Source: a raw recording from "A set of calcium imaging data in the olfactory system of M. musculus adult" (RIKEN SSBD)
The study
In vivo two-photon GCaMP imaging of the adult mouse olfactory system (sensory neuron cell bodies, their axon terminals in glomeruli, and mitral/tufted cells), comparing activity during nasal airflow and during odors at several dilutions.

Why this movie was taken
It is one recording of many, not chosen for what it shows, and may be uneventful. A living, tracheotomized mouse gets artificial sniffing (one cycle per 0.6 s, inferred) and methyl benzoate (1:100, inferred from the file name). GCaMP3, brighter when calcium rises, reports mitral/tufted cells, here probably their dendrites in glomeruli (inferred). Both panels show the same 509 x 509 µm field, 1.99 µm per pixel. Left: fluorescence. Right: dF/F against the mean of 48-53 s: black no change, red to yellow to white increases, blue to cyan decreases. 88 frames, 0.429 s apart, cover 39.9-77.3 s of an 81 s recording. Odor times are not recorded; onset near 55 s is inferred from signal timing in sampled trials of the series. Limits: 3-frame running mean, spatial blur, detector offset not subtracted, no motion or bleaching correction; sniffs are not resolved, and fast flicker or banding may be aliasing.

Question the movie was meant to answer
Does fluorescence in this field change around the inferred odor time, and if so where, when and in which direction?

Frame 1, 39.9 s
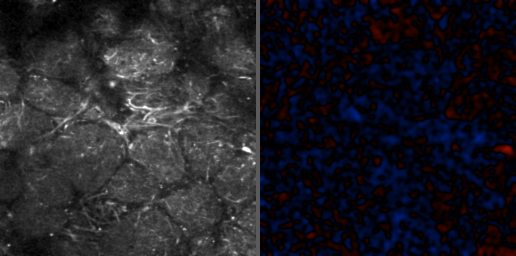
The tissue is the glomerular layer of the olfactory bulb, where sensory axons pass odor information to mitral and tufted cells. Each rounded, finely textured domain, up to about 140 µm across, is probably one glomerulus filled with the GCaMP3-expressing dendritic tufts of these cells. The dark seams are probably shells of unlabelled periglomerular cells, and the bright strands between domains are probably dendrites or other processes of labelled cells.

From other work, axons from sensory neurons expressing the same receptor converge on the same glomerulus and release glutamate onto the tufts, whose depolarization lets calcium in. Local interneurons can restrain that drive, and airflow alone activates the sensory axons of about half of all glomeruli (PMC13116878). Methyl benzoate therefore tests which glomeruli gain calcium above their airflow-driven activity and which lose it.

About 15 s before the inferred odor onset, the mitral/tufted network sits within a few percent of its reference state. Several domains in the middle of the field are 3-5% below reference and two glomerulus-sized patches are 2-4% above it, as spontaneous or airflow-driven activity, or noise, could produce. The stronger increase, about 10%, at a very bright spot on the field's edge is confined to that small structure, so a slight movement in depth could explain it as well as local calcium.

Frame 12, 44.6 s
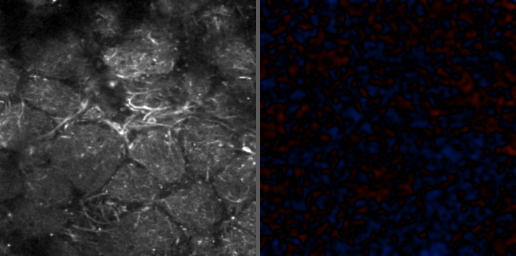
The mitral/tufted network stays near its reference state, with no sustained calcium change about 10 s before the inferred odor onset. Its weak fluctuations sometimes fill glomerulus-sized domains. At 42.5 s one small central glomerulus rises by about 5%, then fades into mottling. By 43.8 s the larger oval glomerulus beside it is raised by about 3% while another neighbor dips by about 2%. By 44.6 s the oval one has slipped slightly below reference, while its neighbor's dip persists.

Because these patches roughly follow glomerular outlines, some may be real: the tufts in one glomerulus share sensory input and could gain or lose calcium together through spontaneous or airflow-driven activity. Their weakness and brevity also leave room for noise, so their order is not evidence of spread between glomeruli. The very bright edge structure falls back to reference by about 43 s, then rises again by 44.6 s; this irregular course still does not separate calcium from movement in depth. An odor response should therefore exceed or outlast this flicker.

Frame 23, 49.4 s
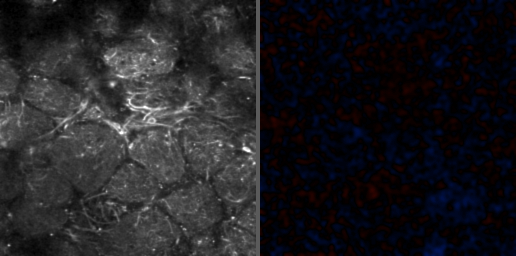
The mitral/tufted network is still at baseline about 5 s before the inferred odor onset, but its weak fluctuations now look more clearly organized by glomerulus. The small central glomerulus rises faintly at 45.5 s, fades, and is slightly raised again at 48.5 s. The larger oval one beside it is raised around 47.6 s. By 49.4 s their neighbor across the dark seam, partly raised at 46.3 s, dips across most of its area.

Repeated, outline-matching changes make pure pixel noise less likely for these domains. Tufts sharing one glomerulus's input probably gain and lose calcium together, perhaps as airflow drive varies or local interneurons restrain it. Regular 0.6 s sniffs sampled at this rate should appear as a ripple of about 1.5 s, faster than most of this alternation, so irregular or spontaneous drive fits better than simple aliasing. Each change is only 2-3% and brief, so the dip is not evidence of sustained inhibition. The mottling also weakens, but these frames now help define the reference, so this need not mean quieter cells.

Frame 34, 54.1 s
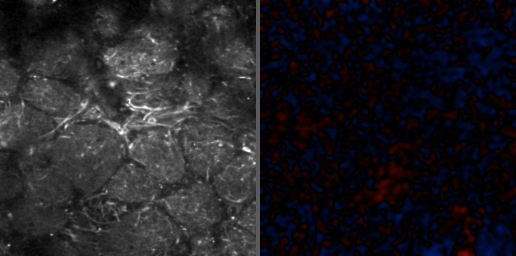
The mitral/tufted network still shows no sustained response about a second before the inferred odor onset. The glomerulus that dipped at 49.4 s is near reference by 50.2 s and faintly raised at 51.9 s, with a patchy rise again at 53.2 s. Such a quick reversal argues against lasting inhibition and fits fluctuating airflow drive or spontaneous activity.

The oval glomerulus gains signal mainly along one side at 52.4-53.2 s while the glomerulus across the seam is patchily lower. Local inhibition could oppose neighbors this way, but changes of 1-2% could equally be noise. By 54.1 s the small central glomerulus is raised again, by about 3%, more than at any point since 49.4 s but less than its brief rise at 42.5 s. Its tufts probably share a brief calcium increase, but one weak rise in a repeatedly fluctuating domain is not yet an odor response. The stronger mottling after 53 s need not mean busier cells, because these frames fall outside the reference period.

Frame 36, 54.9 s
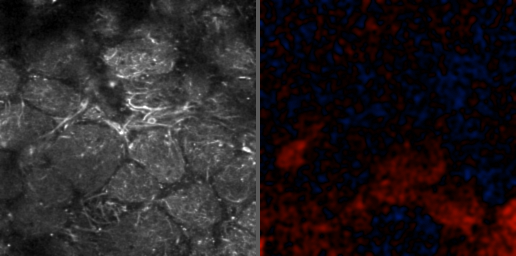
Calcium now rises together in several mitral/tufted glomeruli, probably the start of the odor response. At 54.5 s only the small central glomerulus is clearly raised. By 54.9 s the increase also includes the oval glomerulus beside it, the one toward the lower edge, the corner glomerulus, the wedge between the corner and right-edge ones (strongest here, about 15%) and a compact patch flanking the largest glomerulus, with a weaker, diffuse rise in the lower neuropil beyond it. This breadth exceeds the earlier one-glomerulus flicker, although persistence still has to confirm it.

Methyl benzoate probably activates several receptor types, so their axons release glutamate onto separate sets of tufts at nearly the same time. Spread from one glomerulus to the next is not needed, and the running mean blurs onset by about a frame. The largest glomerulus stays mostly near reference, so the drive looks selective. Faint dips in two glomeruli beside the active ones could reflect interneuron inhibition, but are still within baseline flicker.

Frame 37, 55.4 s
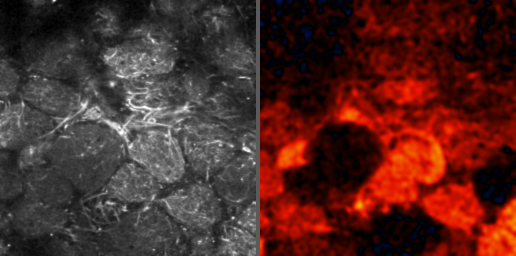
Methyl benzoate now probably drives a strong, widespread mitral/tufted response. Within one frame interval calcium rises well beyond baseline flicker in the small central and oval glomeruli, the one toward the lower edge, the corner glomerulus and the compact patch beside the largest one. Weaker increases join across much of the upper field, so the faint dips seen there at 54.9 s have reversed.

The largest glomerulus stays near reference inside a sharp border of active neighbors, as do the right-edge glomerulus and the region below the small central one. A global brightness change or simple spillover would not spare them so cleanly. Their receptors probably respond weakly to this odor, or local inhibition cancels their drive; the earlier dips in the latter two have not deepened.

The rise also follows strands arching around the oval glomerulus and small hot spots where processes gather, probably dendrites carrying depolarization beyond the tufts. The diffuse component may include out-of-focus neuropil.

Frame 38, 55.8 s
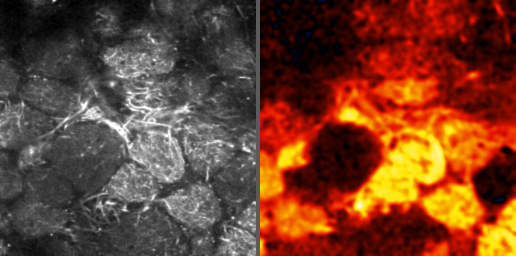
Mitral/tufted calcium keeps climbing in the glomeruli already recruited, so methyl benzoate is probably still depolarizing their tufts. The small central, oval, lower-edge and corner glomeruli now brighten visibly in raw fluorescence too. Having grown steadily since 54.5 s, over about two inferred sniff cycles, the response is well beyond baseline flicker. Input from successive sniffs probably adds up, and GCaMP3's slow kinetics and the running mean smooth the climb.

A second tier strengthens: the strand-rich glomerulus beside the oval one and a patch of neuropil above the arching strands. The brightest upper glomerulus rises only modestly, so resting brightness does not predict response. The strands rise with the tufts, supporting calcium entry along connected dendrites.

The largest and right-edge glomeruli remain near reference. Uncorrected detector offset could understate changes in dim tissue, yet similarly dim glomeruli at the left edge respond strongly, so weak drive or local inhibition is likelier. The region below the small central glomerulus now rises slightly, weakening the case for inhibition there.

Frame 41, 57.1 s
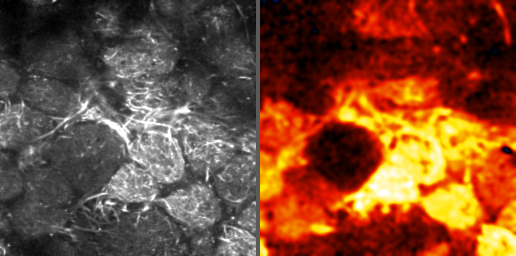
Methyl benzoate's probable drive now splits the glomeruli by time course. The early tufts climb to near their peak by 56.2 s. The small central and corner glomeruli then hold that level, while the oval one eases by 57.1 s, as if the tufts' calcium entry and removal were coming into balance. The strand-rich glomerulus rises and stays high.

The right-edge glomerulus is a late responder: it starts to rise around 56.2 s and has clearly gained calcium, about 40%, across its area by 57.1 s. A dim domain beside the largest glomerulus also climbs slowly, but only to about 20%. Weaker-affinity receptors may need odor to build up over sniffs, or early inhibition may be lifting.

Other tufts respond only transiently. After 56.2 s the brightest upper glomerulus loses more than half of its 33% rise, and the wedge beside the corner glomerulus, the compact patch and the lower-left glomerulus fade by about a third, probably through sensory adaptation or interneuron feedback. Such opposite trends argue against a global brightness drift. The largest glomerulus gains only 6-8%, so its drive is probably weak or cancelled.

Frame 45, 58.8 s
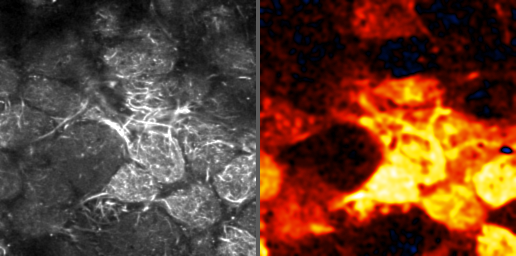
Methyl benzoate's probable response is being redistributed, with one late glomerulus surging while several early ones lose calcium. The right-edge glomerulus climbs steadily from 57.1 s to rank among the strongest by 58.8 s, when its tufts stand out in raw fluorescence. Its climb fits either slow build-up of input through lower-affinity receptors or release from early inhibition.

The transient responders meanwhile shut down. The wedge between the right-edge and corner glomeruli drops from about 64% to 10%, the compact patch flanking the largest glomerulus falls from 51% to about 10%, and the hot spot at its upper rim fades alongside. Fading at a similar pace in places far apart suggests a shared type of input, strong at first and quickly adapting, rather than processes of the same cells. The lower-edge and strand-rich glomeruli ease by about a quarter, whereas the small central and oval ones hold most of their rise, so adaptation or interneuron feedback probably differs between glomeruli.

The brightest upper glomerulus is back at reference from about 58.4 s, and the region below the small central one has nearly lost its small rise. Neither is clearly suppressed, so loss of excitation explains both.

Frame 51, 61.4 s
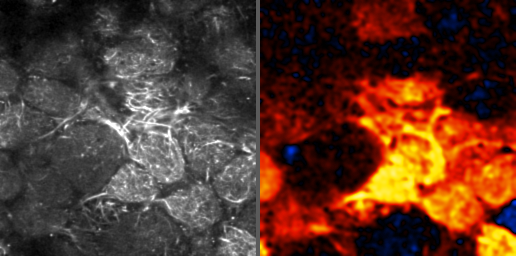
Most responding glomeruli keep elevated calcium but decline slowly, while the right-edge glomerulus loses its rise much faster. That late responder stays near its peak until about 59.7 s, eases at 60.1 s, then drops steeply to about half by 61.4 s. The small central, oval and corner glomeruli lose only about a sixth to a quarter of their rise, at broadly similar rates. The dim late domain beside the largest glomerulus fades too. Adaptation or interneuron feedback may therefore act more strongly on the late responder; the odor ending is also possible, with unequal decay elsewhere.

Sustained decreases now follow excitation in some tufts. The wedge between the right-edge and corner glomeruli and the center of the compact patch, both strongly excited at onset, sink below reference from about 59.2-59.7 s and reach about -13% and -16% by 61.4 s. The region below the small central glomerulus, weakly excited earlier, dips by only about 2%. Loss of airflow-driven activity could do this. In other mice, suppressed mitral/tufted calcium was nearly always matched by less glutamate onto the tufts (PMC8059884), so weaker sensory input is at least as likely a cause as lateral inhibition. Movement in depth remains possible for the tiny patch center.

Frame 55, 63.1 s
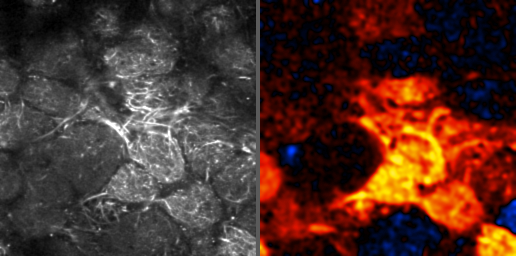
The right-edge glomerulus has now lost most of its response, while the small central, oval and corner glomeruli still hold strong calcium increases of 56-69%. It falls at every step from 61.8 s and keeps only about 15%, a sixth of its peak, by 63.1 s, about 3.4 s after leaving its peak. Calcium clearance and GCaMP3 can therefore return that quickly in this tissue, so the slower glomeruli probably still receive drive or fire persistently, rather than merely showing indicator lag. Odor offset with different after-responses remains possible, as does stronger adaptation or inhibition of the late responder.

A thin process beside its fading tufts and the strand arching above keep somewhat more signal, so they probably belong to other cells. The lower-edge glomerulus eases further, to about 43%.

The region below the small central glomerulus dips more uniformly, to about -4%, supporting sustained suppression, and the center of the compact patch deepens to about -20%. The upper neuropil stays within about 1% of reference on average, too little to separate from bleaching or a small drift.

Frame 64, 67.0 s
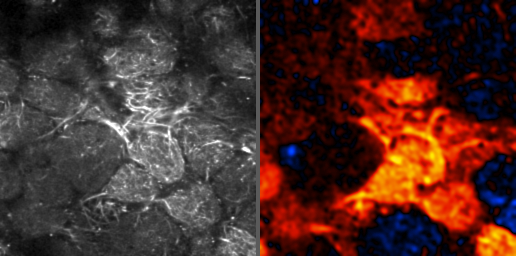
The right-edge glomerulus now passes from excitation into a weak calcium decrease, while its neighbors keep a slowly declining response. Its lower rim, next to the suppressed wedge, dips first, around 64.4 s, followed by the side facing the strand-rich glomerulus; by 67.0 s most of the glomerulus is a few percent below reference and the lower rim is about 11% below, while the center has only just reached it. Calcium clearance alone should only return it to baseline, so its tufts have probably lost some of the airflow-driven activity they had before odor. Reduced sensory input, interneuron inhibition or a hyperpolarization after strong firing could do this. The uneven order may mean central tufts retain calcium longer, that suppression is uneven within the glomerulus, or that signal from the wedge blurs into its rim.

The small central, oval and lower-edge glomeruli fade slightly but stay strongly raised, as does the arching strand, so bleaching or a global drift cannot explain the reversal. These raised glomeruli share a small ripple of about 1.5 s, the period expected when 0.6 s sniffs are sampled at this rate, so their drive probably still arrives with each sniff. The region below the small central glomerulus stays suppressed, and the upper neuropil shows no clear deepening.

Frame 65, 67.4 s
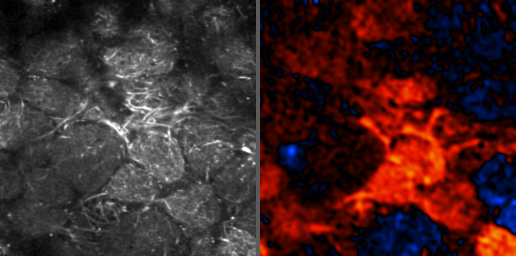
Mitral/tufted cells in the main responding glomeruli now lose calcium together, turning their slow decline into a steep step within one frame interval. The small central and oval glomeruli lose over a third of their rise but stay well above reference. The lower-edge and strand-rich ones lose nearly half, the latter to near reference in places. Because these glomeruli had followed different time courses, a simultaneous fall suggests that they have lost a shared drive, possibly as the odor ends or one sniff's input weakens. Aliased sniff modulation could look similar, although this step is several times larger than the earlier ripple, so the drop must persist to count as offset.

A global dimming is unlikely: the largest glomerulus stays near reference and the upper-left neuropil rises slightly. The corner glomerulus and a short hooked process in the strand-rich area keep about three quarters of their response, so their calcium probably clears more slowly or their drive lasts longer. The arching strand falls in proportion to the tufts it surrounds, as expected of dendrites carrying the same activity. The right-edge glomerulus and the region below the small central one remain suppressed, without a matching rebound.

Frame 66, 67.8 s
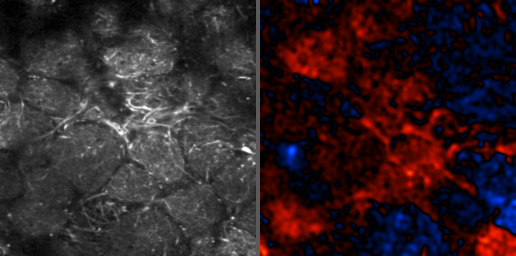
Mitral/tufted cells in the main responding glomeruli lose calcium in a second steep step, so the fall at 67.4 s has persisted and odor offset is now the likelier explanation. The small central and oval glomeruli keep only a weak rise of 12-14%, and the lower-edge and strand-rich ones drop to about reference. Sensory drive has probably stopped, although the running mean may spread one abrupt loss over these frames.

The upper-left glomerulus moves the other way, rising to about 14% across its whole outline although it barely responded during odor. The lower-left one, which faded early, stops falling and holds about 16%. The upper-left tufts may be released from inhibition, or regain airflow-driven activity. Their opposite direction argues against global dimming.

The corner glomerulus loses nearly half its rise but stays strongest. Thin processes and hot spots outlast the tufts around them, including the hooked process and a strand bordering the lower-edge glomerulus, probably because they belong to other cells or clear calcium more slowly.

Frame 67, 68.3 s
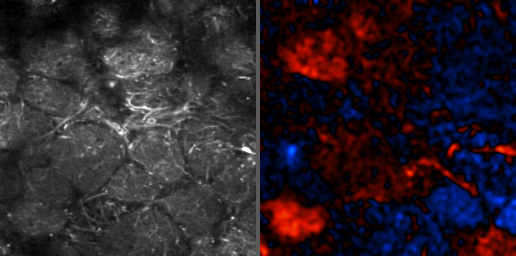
Mitral/tufted cells complete most of the off-response in a third falling step, which makes odor offset still more likely than one weak sniff. The oval glomerulus returns to about reference, with part of it slightly below, while the small central one keeps a weak rise. The corner glomerulus, which had outlasted the others, has now lost most of its increase, so it was probably following the same loss of drive with a delay.

The lower-edge glomerulus dips across nearly its whole area, by about 10%, and parts of the strand-rich one turn weakly negative. Calcium clearance alone would stop at baseline, so reduced sensory input, inhibition or after-hyperpolarization probably lowers their airflow-driven activity. The lower-left glomerulus now turns upward, to about 24%, and the upper-left one gains a little more, supporting rebound from inhibition or renewed airflow drive.

Most arching strands fade with the tufts, as expected if they belong to the same cells. The hooked process and the strand bordering the lower-edge glomerulus stay raised, so slower clearance or continued firing there is likely. The region below the small central glomerulus stays suppressed at about the same depth.

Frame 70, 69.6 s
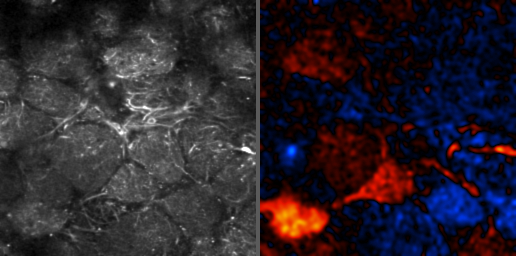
Two mitral/tufted populations now gain calcium after the probable odor offset. The lower-left glomerulus, which faded early during odor, climbs from about 24% at 68.3 s and nearly levels off at 43% by 69.6 s as the strongest response, brightening visibly in raw fluorescence too. The small central glomerulus reverses its fall: its weak remnant at 68.3 s grows across the tuft by 69.1 s, to about 14%, and then holds. Slow calcium clearance cannot produce a new rise, so these cells have probably been driven again, through rebound from inhibition, renewed airflow drive or residual odor.

A thin process at the pointed end of the small central tufts rises with them and probably belongs to the same cells. Another, running up between the largest and oval glomeruli, is only faintly raised, so its owner is uncertain.

The recovery is selective. The upper-left glomerulus loses half of its late rise, so its rebound was brief, while the corner one fades further. The lower-edge glomerulus sinks to about -14%, consistent with lasting suppression; the strand-rich one is only about 2% below reference, where bleaching or drift could contribute, as they could to the weak, broad upper-field decrease.

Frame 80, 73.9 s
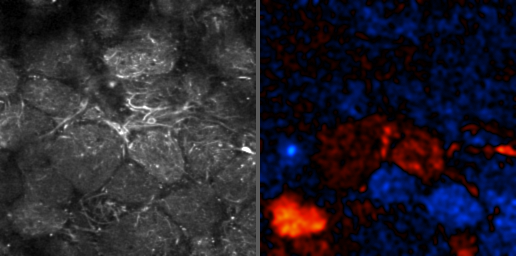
Neighboring mitral/tufted populations trade places well after the probable odor offset. The small central glomerulus stays raised through 70.4 s, loses most of its calcium by 71.7 s, falls below reference by 72.6 s and deepens to about -9% by 73.9 s. The oval glomerulus beside it gains calcium patchily from about 70.4 s, then more uniformly to about 10%, until its tufts visibly brighten in raw fluorescence. Opposite changes that respect the seam argue against bleaching or global drift. In two other recordings of this field the small central one falls the same way while the oval one gains at most about 3%. Lateral inhibition between them is therefore not needed; the fall looks like a fixed after-response, and the oval rise like a separate shift in airflow-driven or spontaneous activity.

The process between the largest and oval glomeruli stays raised while the small central tufts collapse, so it probably belongs to other cells.

The lower-left glomerulus eases only slightly, suggesting sustained after-activity, whereas the upper-left rise is nearly gone by about 70.4 s. The lower-edge glomerulus stays suppressed, while the hooked process and bordering strand weaken by 73.9 s.

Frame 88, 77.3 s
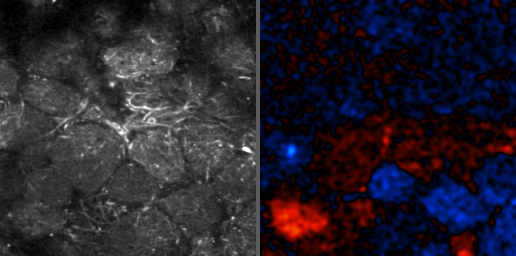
Mitral/tufted activity has not returned to its pre-odor pattern about 10 s after the probable odor offset. The oval glomerulus loses part of its late rise from about 75.6 s, keeping most calcium along its lower rim. The strand-rich glomerulus beside it goes from patchily low at 73.9 s to a weak rise of about 4% across its area in the last frame, which weakens the case for lasting suppression there but is too brief and small to call a response. Shifts in airflow-driven activity, rebound from inhibition or shared local input could each produce these changes; the frames do not show spread across the seam.

The small central, lower-edge and right-edge glomeruli stay 7-12% below reference while the lower-left one loses about a third of its after-response, from 37% to 25%, so neither bleaching nor drift alone explains the pattern. The largest glomerulus, almost unresponsive during the odor, still carries the weak rise of about 5% that it has held since the odor apparently ended, probably altered background drive.

Methyl benzoate therefore probably evokes glomerulus-specific excitation from about 54.5 s, then mixed suppression and after-activity following the steep fall near 67.4 s.

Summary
Sensory axons sharing a receptor converge on one glomerulus and excite its mitral/tufted tufts; local interneurons can restrain them. GCaMP3 reports the resulting calcium. From 39.9 to 54.1 s the tufts showed only weak, brief fluctuations of a few percent, some matching glomerular outlines. From about 54.5-54.9 s several glomeruli gained calcium together, probably because methyl benzoate activated several receptor types. The small central, oval, lower-edge and corner glomeruli climbed to about 95-130% at 56.2-57.5 s and declined slowly. A transient group, including the brightest upper glomerulus, a compact patch beside the largest one and a wedge beside the corner one, peaked at 56.2 s and had mostly faded by 58-59 s; the wedge and the patch center then stayed below reference. The right-edge glomerulus started later, peaked around 58.8-59.7 s and was weakly below reference by 67.0 s. The largest glomerulus gained no more than 8%, and the region below the small central one, briefly excited, was weakly suppressed from about 60.1 s. Between 67.0 and 68.3 s most remaining responses fell steeply, probably at odor offset. Afterward the upper-left glomerulus rose briefly, the lower-left one was strongly reactivated, the small central one briefly recovered and then sank below reference, and the oval one rose again. Activity had not returned to its earlier pattern by 77.3 s.

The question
Yes, fluorescence changes around the inferred odor time, in both directions. The movie answers where, when and which direction clearly, but attribution to odor only partly. Increases begin at 54.5-54.9 s in the central and lower glomeruli, strengthen sharply at 55.4 s and remain strong at 61.4 s. Decreases below reference appear in the wedge and the patch center from about 59.2-59.7 s, beneath the small central glomerulus from about 60.1 s and in the right-edge one by 67.0 s. The 67.8 s frame shows the probable off-response, and 77.3 s shows mixed after-activity. Sharp glomerular borders and opposite trends exclude global brightness drift as the main cause, and in-plane movement stayed below about 1 µm. Two other recordings of this field repeat the onset, the right-edge delay, the steep fall near 67 s and the lower-left, upper-left and small central after-responses at almost the same times, so these are locked to the trial and not chance fluctuations. Without recorded odor times or a blank-air control, odor causation and offset remain inferred, and movement in depth could contribute to weak dips.

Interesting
1. The right-edge glomerulus rises late and is back to reference while its neighbors stay active. Low-affinity input followed by adaptation or inhibition could explain this. The delay repeats in all three recordings, but the return takes longer in one repeat and neither repeat is below reference by 67.0 s, so suppression during odor is uncertain here. In other mice, slow rises and suppression in these cells closely follow the glutamate they receive (PMC8059884), which favors changing excitatory input. Imaging its sensory terminals across dilutions, then blocking GABA receptors, would separate input from local inhibition.

2. The lower-left glomerulus responds early, fades from 56.2 s, then rises again from 68.3 s and remains raised at 77.3 s. This could be rebound from inhibition, renewed airflow drive or residual odor. I am confident of the second rise, which repeats, but not its cause. Varying odor duration, monitoring odor concentration and stopping airflow after odor would test these.

3. The small central glomerulus sinks below reference by 72.6 s while the oval one beside it rises. Only the fall repeats in the other recordings; the oval one gains at most about 3% there. Lateral coupling is therefore unlikely to be strong, and the oval rise may be an independent fluctuation. More trials, noise correlations and selective activation of one glomerulus would test coupling.

